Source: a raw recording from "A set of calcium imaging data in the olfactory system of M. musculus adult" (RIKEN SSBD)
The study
In vivo two-photon GCaMP imaging of the adult mouse olfactory system (sensory neurons, their axon terminals, mitral/tufted cells), comparing activity during different nasal airflows and during odors at several dilutions.

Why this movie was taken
It is one of several trials pairing valeraldehyde or benzaldehyde (1:100) with periodic or continuous airflow; it was not selected for what it shows. This trial is valeraldehyde with periodic airflow, one artificial sniff per 0.6 s; a second trial has the same caption. Odor, dilution, airflow and the structure imaged (mitral/tufted cell dendrites in glomeruli, olfactory bulb) are inferred, not recorded; the GCaMP variant is unknown. Both panels show the same 509 x 24 µm strip (0.66 µm per pixel). Top: gray fluorescence. Bottom: dF/F against the 47-52 s mean, blurred by 4 µm: black no change, red +30%, yellow +80%, white +150% or more, blue -25%, cyan -50%. The 207 frames, each the mean of 3 scans, are 0.106 s apart, covering 47.0-68.8 s of a 76 s recording. Odor onset, about 54 s, is inferred from other signals in the series; offset is unknown. There is no motion or bleaching correction, and no breathing trace. No structure is labelled in the frames.

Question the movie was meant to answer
Does fluorescence along the strip change with the sniff cycle or the odor, and if so where, when and in which direction?

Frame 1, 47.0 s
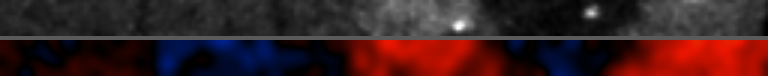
Mitral and tufted cells, the output neurons of the olfactory bulb, are probably what fills this strip. Each sends an apical dendritic tuft into one glomerulus, where axons of sensory neurons sharing one odorant receptor release glutamate onto it, while periglomerular interneurons and, deeper, granule cells provide inhibition. GCaMP brightens as calcium enters through glutamate receptors and voltage-gated channels, so it follows excitation with a lag. In other work, many sensory neurons also respond to the mechanical force of airflow, which is thought to drive most breathing-locked bulb activity (PMC8007577), so sniffing can pace the bulb without odor. The trial asks how valeraldehyde, inferred to arrive near 54 s, adds to a puff every 0.6 s.

Before odor, two stretches of tissue, each roughly 90 µm wide and so about the size of a glomerulus, already stand 20–25% above their own 47–52 s average. They coincide with the brighter neuropil. The dim stretch between them is about 80 µm across, broad for a border, so it may be another glomerulus with little calcium at rest rather than a septum or vessel. Other tissue sits near or slightly below its mean. The two bright spots, each about 8 µm wide, may be somata or dendrites in cross-section. Two glomeruli caught in an airflow-driven calcium rise would fit, but spontaneous activity or brain movement could look the same in one frame; repetition every 0.6 s would favour airflow.

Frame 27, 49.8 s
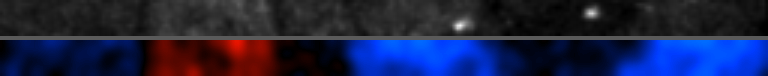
The glomeruli are already rising and falling once per puff, well before the inferred odor onset, and not in unison. The paired glomeruli complete five cycles in this interval, peaking near 47.5, 48.2, 48.7, 49.3 and, at the start, 47.0 s, with troughs near 47.3, 48.0, 48.5, 49.1 and 49.7–49.8 s. Each swing runs from about 25% above their mean to about 25% below it, and the spacing is 0.6 s. A third territory, about 85 µm wide and sharply bounded, keeps the same tempo at lower amplitude: it is 5–12% up at 47.4, 48.5–48.6, 49.2 and 49.8 s, when the pair is low or only starting to rise.

This repetition makes airflow the likely pacemaker: each puff probably excites sensory neurons, whose glutamate drives calcium into mitral/tufted tufts, with clearance between puffs. Different receptor-defined inputs, or local inhibition, could set different phases. Steady borders and different phases argue against simple brain movement. Negative values need not mean inhibition, since the reference averages peaks with troughs.

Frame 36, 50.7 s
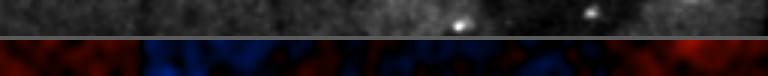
Mitral/tufted tufts in the paired glomeruli go through another full calcium cycle at the airflow's tempo. They climb from about 25% below their mean at 49.8 s to a peak near 50.0 s, fall below the mean by 50.2 s, and peak again near 50.5–50.6 s. That spacing matches the 0.6 s puff interval. In a companion trial with continuous instead of pulsed airflow, the same strip shows no such rhythm before odor, so airflow-paced drive is now much more likely than spontaneous activity or heartbeat.

The third territory keeps the same tempo but is high at 49.8 and 50.4 s, 0.1–0.2 s before the pair. A weaker region on its far side from the pair is raised at 50.1–50.2 and again at 50.7 s, just after the pair. Without an airflow trace, phase relative to the puff stays unknown. Different receptor inputs or local inhibition probably set these offsets. The pair also differ slightly: at 50.7 s the outer one stays a little raised while its partner is near its mean.

The bright spot in the gap holds its position to within a micrometre, arguing against lateral movement; axial pulsation remains possible, though a uniform shift would not readily give several phases.

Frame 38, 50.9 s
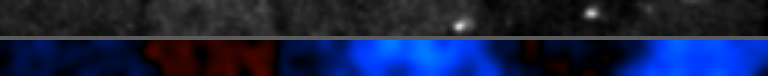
Mitral/tufted tufts in the paired glomeruli are losing calcium fast between two airflow-paced excitations, probably because glutamate release has paused while pumps and exchangers clear the calcium. The inner glomerulus drops first, from near its mean to about 19% below within one frame, then to 27% below. The outer one starts still raised, is 11% below when its partner is already at 19%, and reaches a similar low by 50.9 s, so its fall runs a fraction of a frame later, supporting the small offset noted earlier.

The third territory does the opposite, rising from slightly below its mean to about 5% above it, about 0.5 s after its 50.4 s high, close to one puff interval. The weak region beyond it falls from slightly above its mean to slightly below.

Such a steep fall is quick for many GCaMPs, so axial movement could contribute. However, the small bright spot in the gap, which should be sensitive to focus, stays constant while nearby neuropil dims, favouring local calcium change. The spot inside the inner glomerulus does dim, by about a quarter, but only by as much as the neuropil around it. Inhibition may sharpen the fall, but this signal cannot show that.

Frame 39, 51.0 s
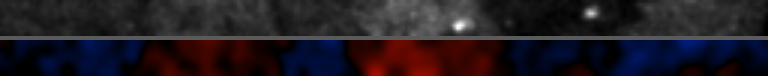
A new airflow-paced excitation is starting, and the inner glomerulus of the pair enters it first. Its mitral/tufted tufts swing from about 27% below their mean to 11% above within one frame, as neuropil across its visible width brightens together. The outer glomerulus has recovered only to slightly below its mean. Since the inner one also fell first, its whole cycle seems to run a fraction of a frame earlier, a few hundredths of a second, rather than its response simply being shorter. Differences in when each receptor-defined input arrives, or in local inhibition, could set that delay.

Such a broad, abrupt rise suggests many tufts sharing a synchronous volley of glutamate; in other work, mitral cells of one glomerulus also fire together through electrical coupling of their dendrites (PMC8553344).

The third territory remains about 5% raised, roughly 0.6 s after its 50.4 s high, so it again precedes the pair but now overlaps the inner one. The gap's bright spot stays constant, weakening a focus-shift explanation; the spot inside the inner glomerulus brightens along with its neuropil.

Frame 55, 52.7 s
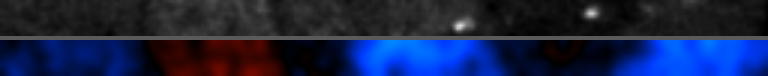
Mitral/tufted tufts in the pair of glomeruli and in the third territory are excited at different, fixed phases of each artificial sniff. The pair peaks at 51.1, 51.7–51.8 and 52.3 s, 20–30% above its mean, with troughs near 51.5, 52.1 and now, about 23–28% below. The third territory is high at 51.6, 52.2 and 52.7 s and low between. It therefore peaks while the pair is at its low or just starting to rise, 0.15–0.2 s before the pair's own peak. Because the pair rises in about 0.2 s and falls over about 0.4 s, this amounts to a lead of roughly a third of a cycle, not a mirror image. The recurrence suits the 0.6 s puffs.

The inner glomerulus falls before its partner at 51.3 s and is less depressed at 52.2 s, consistent with its slightly earlier cycle. The weak region beyond the third territory runs about 0.13 s behind the inner glomerulus, so it is these two, the weak region and the third territory, that mostly oppose each other. Staggered receptor inputs, lateral inhibition or both probably set these phases.

The spot in the gap stays constant throughout, arguing against focus shifts. Any odor effect must stand out from this pre-odor rhythm.

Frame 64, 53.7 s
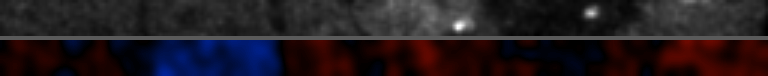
Mitral/tufted tufts in the paired glomeruli complete another airflow-paced calcium cycle and begin the next, with no sign yet of odor. From about 27% below their mean they jump to 22–30% above within 0.2 s, at 52.9 s. They then fall through a small elevation at 53.0 and a slight deficit at 53.1 to the next trough at 53.3–53.4, and peak again near 53.5–53.6 s. This faster rise than fall suits a synchronous glutamate volley, followed by calcium clearance and indicator decay. At 53.8–53.9 s in earlier cycles' terms, the pair would next fall; by 53.7 s both have already come back almost to their means.

The weak region is highest at 53.0–53.1 s, trailing the pair by 0.1–0.2 s and standing about half a cycle from the third territory, which is lowest at the same moments and starts to rise at 53.3 s as the other areas fall. Each area thus keeps its own place in the sniff: third territory first, then the inner and outer glomeruli, then the weak region. Staggered receptor inputs or lateral inhibition probably set this sequence. The gap spot stays nearly steady, so focus shifts alone remain an unlikely cause.

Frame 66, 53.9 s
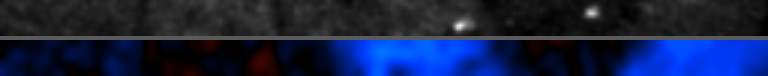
The paired glomeruli finish another airflow-paced cycle as their mitral/tufted tufts drop from slightly raised calcium at 53.7 s to about 25% below their mean at 53.9 s. This trough comes about 0.6 s after the one at 53.3 s and is of similar depth, so it probably reflects the usual pause in glutamate release between puffs, with calcium extrusion and indicator decay, rather than odor-evoked suppression. The inner glomerulus is already clearly below its mean at 53.8 s, while its partner is less depressed, so it again leads the fall.

The third territory does the reverse, recovering from a deficit to about its mean with a few raised patches, as expected for its earlier phase. The weak region slips slightly below its mean.

The gap spot stays nearly steady, so a general focus shift remains unlikely. With odor inferred near 54 s, the next rise is the first useful test: valeraldehyde should change its height, timing or duration if these glomeruli respond to it.

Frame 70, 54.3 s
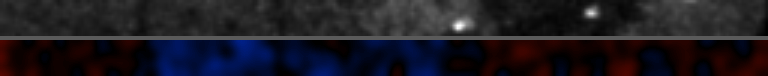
Mitral/tufted tufts in the paired glomeruli go through another ordinary airflow-paced excitation, so valeraldehyde has not visibly changed them yet. The inner glomerulus again leads: by 54.0 s it has recovered nearly to its mean while its partner is still well below. It peaks near 30% at 54.1 s, with the outer one at roughly 20%. The outer nearly holds that level at 54.2 s as the inner declines, and by 54.3 s the inner is slightly below its mean and the outer near its own.

This peak comes about one puff interval after the last, with a height like that at 52.9 s, so timing and size fit the existing rhythm. The third territory is modestly raised at 54.0 s and falls as the pair rises; the weak region rises last, at 54.3 s.

One unaltered cycle does not show these glomeruli are insensitive. The onset is only inferred, and odor must still cross the mucus and trigger receptor signalling, which in other work adds roughly 0.1 s or more.

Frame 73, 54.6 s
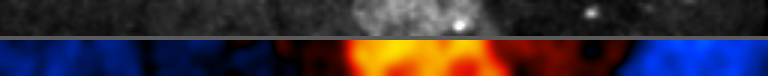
Mitral/tufted tufts in the inner glomerulus now give what is probably their first response to valeraldehyde. After about 20% below their mean at 54.4 s they are already slightly raised at 54.5 s, when at the same point of earlier sniffs they were still 27% below, and by 54.6 s they average about 60%, with parts near 75%: roughly twice any earlier peak. So the response is both larger and about 0.1 s earlier in the sniff cycle. Stronger drive reaching threshold sooner would explain that, though a small change of airflow when odor is switched on could also advance it. The rise spans the roughly 90 µm glomerulus and stops sharply at its border, so a synchronous volley from one receptor-defined input fits well.

Its outer partner stays 22–26% below its mean at 54.5–54.6 s, when its own rise would normally be under way. The weak region also fails to recover and falls to about 10% below. Delayed or lost input, or lateral inhibition, could hold them down. The third territory keeps its modest rhythm, peaking at 54.5 s. The gap brightens by about 10%, more than the inner glomerulus's scattered light has ever added, so its own neuropil is probably starting to respond; its spot stays steady. One cycle needs confirmation.

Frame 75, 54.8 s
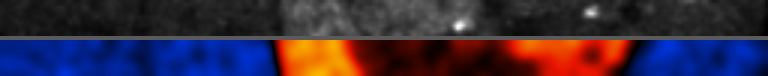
Valeraldehyde is now probably recruiting neighbouring tissue in sequence, each area on its own delay. As mitral/tufted tufts in the inner glomerulus fall from about 63% to 39% at 54.7 s and near 7% at 54.8 s, a sharply bounded strip about 45 µm wide, between it and the third territory, climbs from near its mean through about 30% to nearly 60%. The tissue around the gap spot also rises to 30–40% and holds there. It brightens while its neighbour dims, so it is active neuropil, probably another glomerulus cut through. Because it is so dim at rest, this is a smaller absolute calcium signal than the strip's. Differing receptor affinities or local circuits could set the 0.1–0.2 s delays.

The outer glomerulus makes only a stunted rise, from about 22% to 12% below its mean, where it would normally reach 20% above. The weak region stays 10–14% below without its usual late rise, and the third territory dips to about 15% below, deeper than in any sniff before odor. Lateral inhibition is a plausible cause, though reduced sensory input would look alike. The gap spot itself is unchanged once its brightened surroundings are allowed for, arguing against focus shift.

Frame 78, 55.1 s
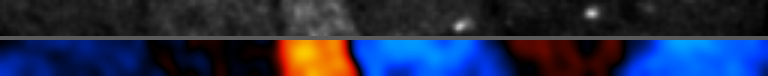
Valeraldehyde has probably split the glomeruli into separate response types. Mitral/tufted tufts in the narrow strip between the inner glomerulus and the third territory peak at about 80% at 54.9 s, some 0.3 s after the inner one, then decline only to about 57% by 55.1–55.2 s. Prolonged glutamate input or self-sustaining glomerular excitation could hold calcium up. The gap neuropil fades from 30–40% to near 10%.

The inner glomerulus instead continues from slightly raised to about 30% below its mean. Its excitation was therefore brief, and this low is only a little deeper than its usual trough, though inhibition may contribute.

The outer glomerulus sinks to a similar level after its stunted rise, which strengthens the case that most of its airflow-driven excitation was lost in this sniff. Its trough is also close to the usual one, so what has gone is mainly the peak. Lateral inhibition or reduced sensory input could explain this. The third territory recovers from 15% below to about its mean by 55.1–55.2 s, roughly 0.6 s after its last high, so airflow pacing persists there, around a lowered level. The gap spot remains steady as tissue changes in opposite directions, arguing against a focus shift.

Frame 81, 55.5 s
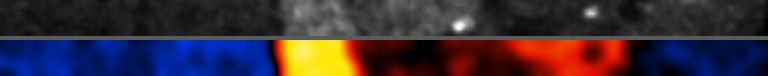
Airflow-paced excitation returns on top of a sustained odor response, probably the second sniff of valeraldehyde. Mitral/tufted tufts in the narrow strip climb from about 57% to 74% at 55.3 s and about 90% at 55.4–55.5 s. The new volley arrives before calcium from the last has cleared, so the two sum; this makes purely self-sustaining excitation less necessary.

The inner glomerulus jumps from about 30% below its mean to slightly above it by 55.3 s, peaks near 25% at 55.4 s, and is already falling at 55.5 s. This peak is less than half its 54.6 s one and no larger than those before odor. It falls at the ordinary point of the sniff; the 0.7 s since the last peak is long mainly because that first response came early. So its large, early response was transient, perhaps curtailed by inhibition or adaptation. The gap neuropil trails it, reaching about 30–40% at 55.5 s around its steady spot.

The outer glomerulus cycles again but only just reaches its mean, and the third territory slips to about 15% below its own. The weak region stays low, without its usual late rise. Lateral inhibition or reduced receptor input could explain this broad depression.

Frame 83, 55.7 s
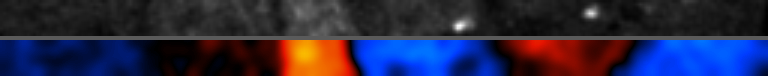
Mitral/tufted tufts are probably losing calcium between two odor-laden sniffs, each area at its own rate. The inner glomerulus falls fastest, from slightly above its mean to 15% below at 55.6 s and about 26% below at 55.7 s. That is its ordinary trough, a little shallower than its 55.1 s low one puff interval earlier, so ordinary clearance between volleys explains it without extra inhibition. The outer glomerulus sinks similarly, from a much smaller peak.

The narrow strip drops from near 90% to about 50%, faster than after its first peak, so its drive is not simply held on. Yet it stays well above its mean, as if calcium from successive volleys still carries over. The gap neuropil holds at 55.6 s and then fades to 15–20%, again trailing the inner glomerulus.

The third territory rises from about 15% below its mean to just above it, 0.6 s after its 55.1 s recovery. Its airflow rhythm therefore survives the odor, weakening the idea of sustained suppression there; the weak region stays low.

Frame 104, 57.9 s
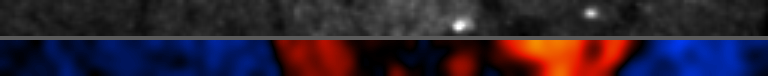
Valeraldehyde excitation is shifting between glomeruli over successive sniffs. Mitral/tufted tufts in the narrow strip still respond to each sniff but ever less: their peaks fall from about 65% at 55.9–56.0 s to 48% at 56.7, 32% at 57.2 and 16% at 57.8–57.9 s, and from 57.0 s they return to their mean in between. Receptor adaptation, depressed glutamate release or growing inhibition could explain this decline. In other work, glutamate release onto mitral/tufted dendrites itself adapts over sniffs in some glomeruli and builds in others (PMC8059884).

The gap neuropil instead holds its response. Its peaks stay at 30–40%, with the brightest part near 50%, while its low points rise from about 10% to 20%, so calcium from repeated volleys probably sums.

The inner glomerulus keeps swinging, from 22–26% below its mean to 35–41% above. Its bright spot stays near its baseline as surrounding neuropil falls, perhaps because that soma or dendrite clears calcium more slowly.

The outer glomerulus and weak region remain below their means throughout. The outer one still cycles, but peaks about 10% below its mean while its troughs hardly deepen, so it has mostly lost its airflow-driven excitation; reduced input or inhibition would fit, though bleaching could contribute. The third territory still peaks, at about 10% at 57.6 s.

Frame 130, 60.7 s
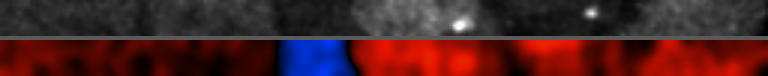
Valeraldehyde's grip on the bulb may be loosening, because the two suppressed areas recover together at 60.7 s. Mitral/tufted tufts in the outer glomerulus, still 11–30% below their mean through 60.6 s, reach about 19% above it, and the weak region rises to about 10%, higher than at any time before. At this point of earlier odor sniffs they stood about 15% and 9% below. This recovery makes bleaching an unlikely main cause of their long depression and favours reversible inhibition or lost input. Odor leaving the nose, rebound from inhibition, or both could release them, but the offset is unknown and one frame cannot establish the change.

The narrow strip falls the other way, to about 18% below its mean. Its sniff responses had been fading, from about 19% at 58.5 s to 5% at 60.2–60.3 s, with dips of 10–14% below between. The gap neuropil is at 21%, but that is near its ordinary low point in the cycle, so it does not yet show release.

Before that, most responses were stable. The inner glomerulus still swings each sniff, from about 40% above its mean to 26% below, and the gap rises to about 35–43% and falls without reaching its mean. Opposite changes around a steady gap spot argue against a focus shift.

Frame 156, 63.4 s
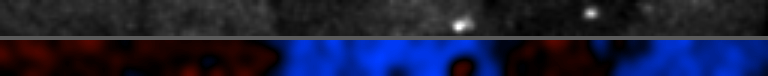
Odor excitation has probably ended, and mitral/tufted tufts are back under mainly airflow-paced drive. The most striking event is in the weak region, which overshoots: it peaks at about 20% at 60.9 s, 16% at 61.5 s, 11% at 62.1 s and 9–10% at 62.7–63.3 s, against no more than about 8% in any sniff before odor. Such a decaying rebound fits release from inhibition, or a transient excess of input once odor is gone.

The outer glomerulus again follows its partner at full size, without overshoot: both peak at 61.3, 62.0, 62.5 and 63.1 s, the inner at 28–35% and the outer at 20–26%, with lows of about 20–27% between. At 63.0 s the inner one is near its mean while the outer is 10% below, so the inner again leads the rise. This strengthens reversible inhibition or lost input as the cause of the earlier depression. The gap neuropil loses its response within about two sniffs and settles within 10% of its mean.

The narrow strip, once the strongest responder, is deepest at 61.1 s, about 27% below its mean, and by 63 s ranges from 11 to 20% below. Lasting adaptation, transmitter depletion, presynaptic inhibition or calcium-activated hyperpolarization could produce this undershoot; general bleaching fits poorly, because its neighbours recover. The third territory keeps its weak rhythm, ahead of the pair.

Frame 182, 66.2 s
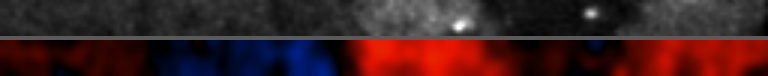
Mitral/tufted tufts keep following airflow, with no sign of the odor response returning. The paired glomeruli swing together once per puff across their pre-odor range: peaks near 63.7, 64.3, 64.9, 65.5 and 66.1 s put the inner one about 32–37% and the outer one about 19–25% above their means, and both fall 20–28% below between. At 64.8 s the inner glomerulus is slightly raised and its partner about 10% below, so the inner still leads the rise. The third territory is modestly high at that moment and falls as the pair peaks, so its earlier phase survives too.

The narrow strip is relaxing slowly from its undershoot, from about 12–21% below its mean per sniff at 63.5–63.7 s to 7–13% by 66 s, with a small sniff rhythm on top, while the gap neuropil stays near its mean. The weak region's rebound has faded close to its pre-odor size. Such a slow, local return of the strip fits recovery from receptor adaptation, transmitter depletion or lingering inhibition, and makes bleaching less likely, but baseline drift cannot be excluded.

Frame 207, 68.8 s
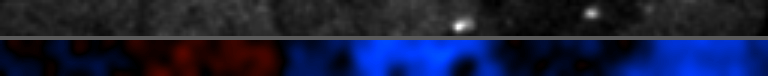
The bulb ends the movie in its airflow-paced state, with mitral/tufted tufts repeating nearly the same sequence at every puff. The paired glomeruli peak at 66.7, 67.3, 67.9 and 68.5 s, the inner at 30–36% and the outer at 21–23%, and fall 20–27% below their means between, as now. At 66.6 and 68.4 s the inner one is already raised while its partner is near or below its mean, with the third territory modestly high. The inner glomerulus is lower than its partner at 67.6 s as the weak region peaks, fitting its earlier fall and that region's late phase.

The narrow strip touches its mean at 68.0–68.1 s but dips about 10% below again at 68.3 s, so its recovery is nearly complete, with a faint sniff rhythm on top. The gap neuropil stays near baseline.

Overall, airflow probably sets a distinct phase for each glomerulus, while valeraldehyde reversibly excites some and removes the airflow response of others. Receptor input and inhibition could both contribute; this signal cannot separate them. A second trial with the same caption gives the same sequence, so within this animal's series it is reproducible.

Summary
Mitral/tufted cells probably fill the strip, their tufts collecting glutamate from receptor-specific sensory axons while local interneurons inhibit. GCaMP reports the resulting calcium with a lag. From 47.0 to 54.3 s, two glomeruli on either side of a dim gap swing every 0.6 s, almost certainly driven by airflow. The inner one leads by a few hundredths of a second, a third territory peaks 0.15–0.2 s before it, and a weak region follows about 0.13 s after.

At 54.5–54.6 s the inner glomerulus rises early and to about 60%, probably valeraldehyde's first visible effect. A narrow strip beside it reaches 80–90% over two sniffs, then fades to under 20% by 57.9 s. Gap neuropil responds at every sniff, peaking at 30–40%. The outer glomerulus loses most of its rise and, with the weak region, stays low until about 60.6 s. At 60.7 s both recover; the weak region overshoots to about 20% and settles over some two seconds, and gap excitation fades. The narrow strip undershoots by up to 27%, then slowly recovers, while airflow-paced cycling continues to 68.8 s.

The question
Largely answered. Fluorescence changes with the artificial sniff: the inner glomerulus by about 30% each way, the outer by about 25%, the third territory by 5–10% with a lead of roughly a third of a cycle (47.0–54.3 s). This rhythm is absent before odor in a companion trial with continuous airflow, so airflow pulses drive it. An odor-like change starts at 54.5–54.6 s: brief extra excitation in the inner glomerulus, larger but adapting excitation in the narrow strip, sustained excitation in the gap, and lower signal in the outer glomerulus and weak region, reversing at 60.7 s. A second valeraldehyde trial repeats all of this, and a benzaldehyde trial changes within a few tenths of a second of the same start with a different pattern. Opposite changes around a stable gap spot argue against movement or bleaching alone. Without airflow or odor traces, phase relative to each puff and response latency remain inferred.

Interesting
1. Neighbouring glomeruli keep different sniff phases, the same before and after odor and in a second trial. Phase might carry receptor identity, or reflect lateral inhibition. I am confident of the offsets, not their cause. Recording airflow and sensory terminals together, then changing puff rate, would separate fixed delays from fixed phases.

2. The outer glomerulus loses its rise just as its partner responds early and strongly, and regains it as odor excitation fades. Its troughs hardly deepen, so odor mainly removes airflow-driven excitation. This could be lateral inhibition or reduced receptor input; in other work, falls in mitral/tufted calcium nearly always came with a fall in glutamate input (PMC8059884), which favours the second. The suppression is secure; the mechanism is open. Imaging glutamate release there, with GABA receptors blocked locally, would help, as would odor-free trials.

3. The narrow strip adapts over about six sniffs and undershoots for several seconds, while gap neuropil keeps responding and the weak region rebounds. Adaptation, transmitter depletion or presynaptic inhibition could explain the strip; in other work bulb output can decline while sensory input stays stable (PMC8474650). I am fairly sure of the pattern, since a second trial repeats it, but not of the cause. Trials varying odor concentration and duration, with axon-terminal imaging, would test this.

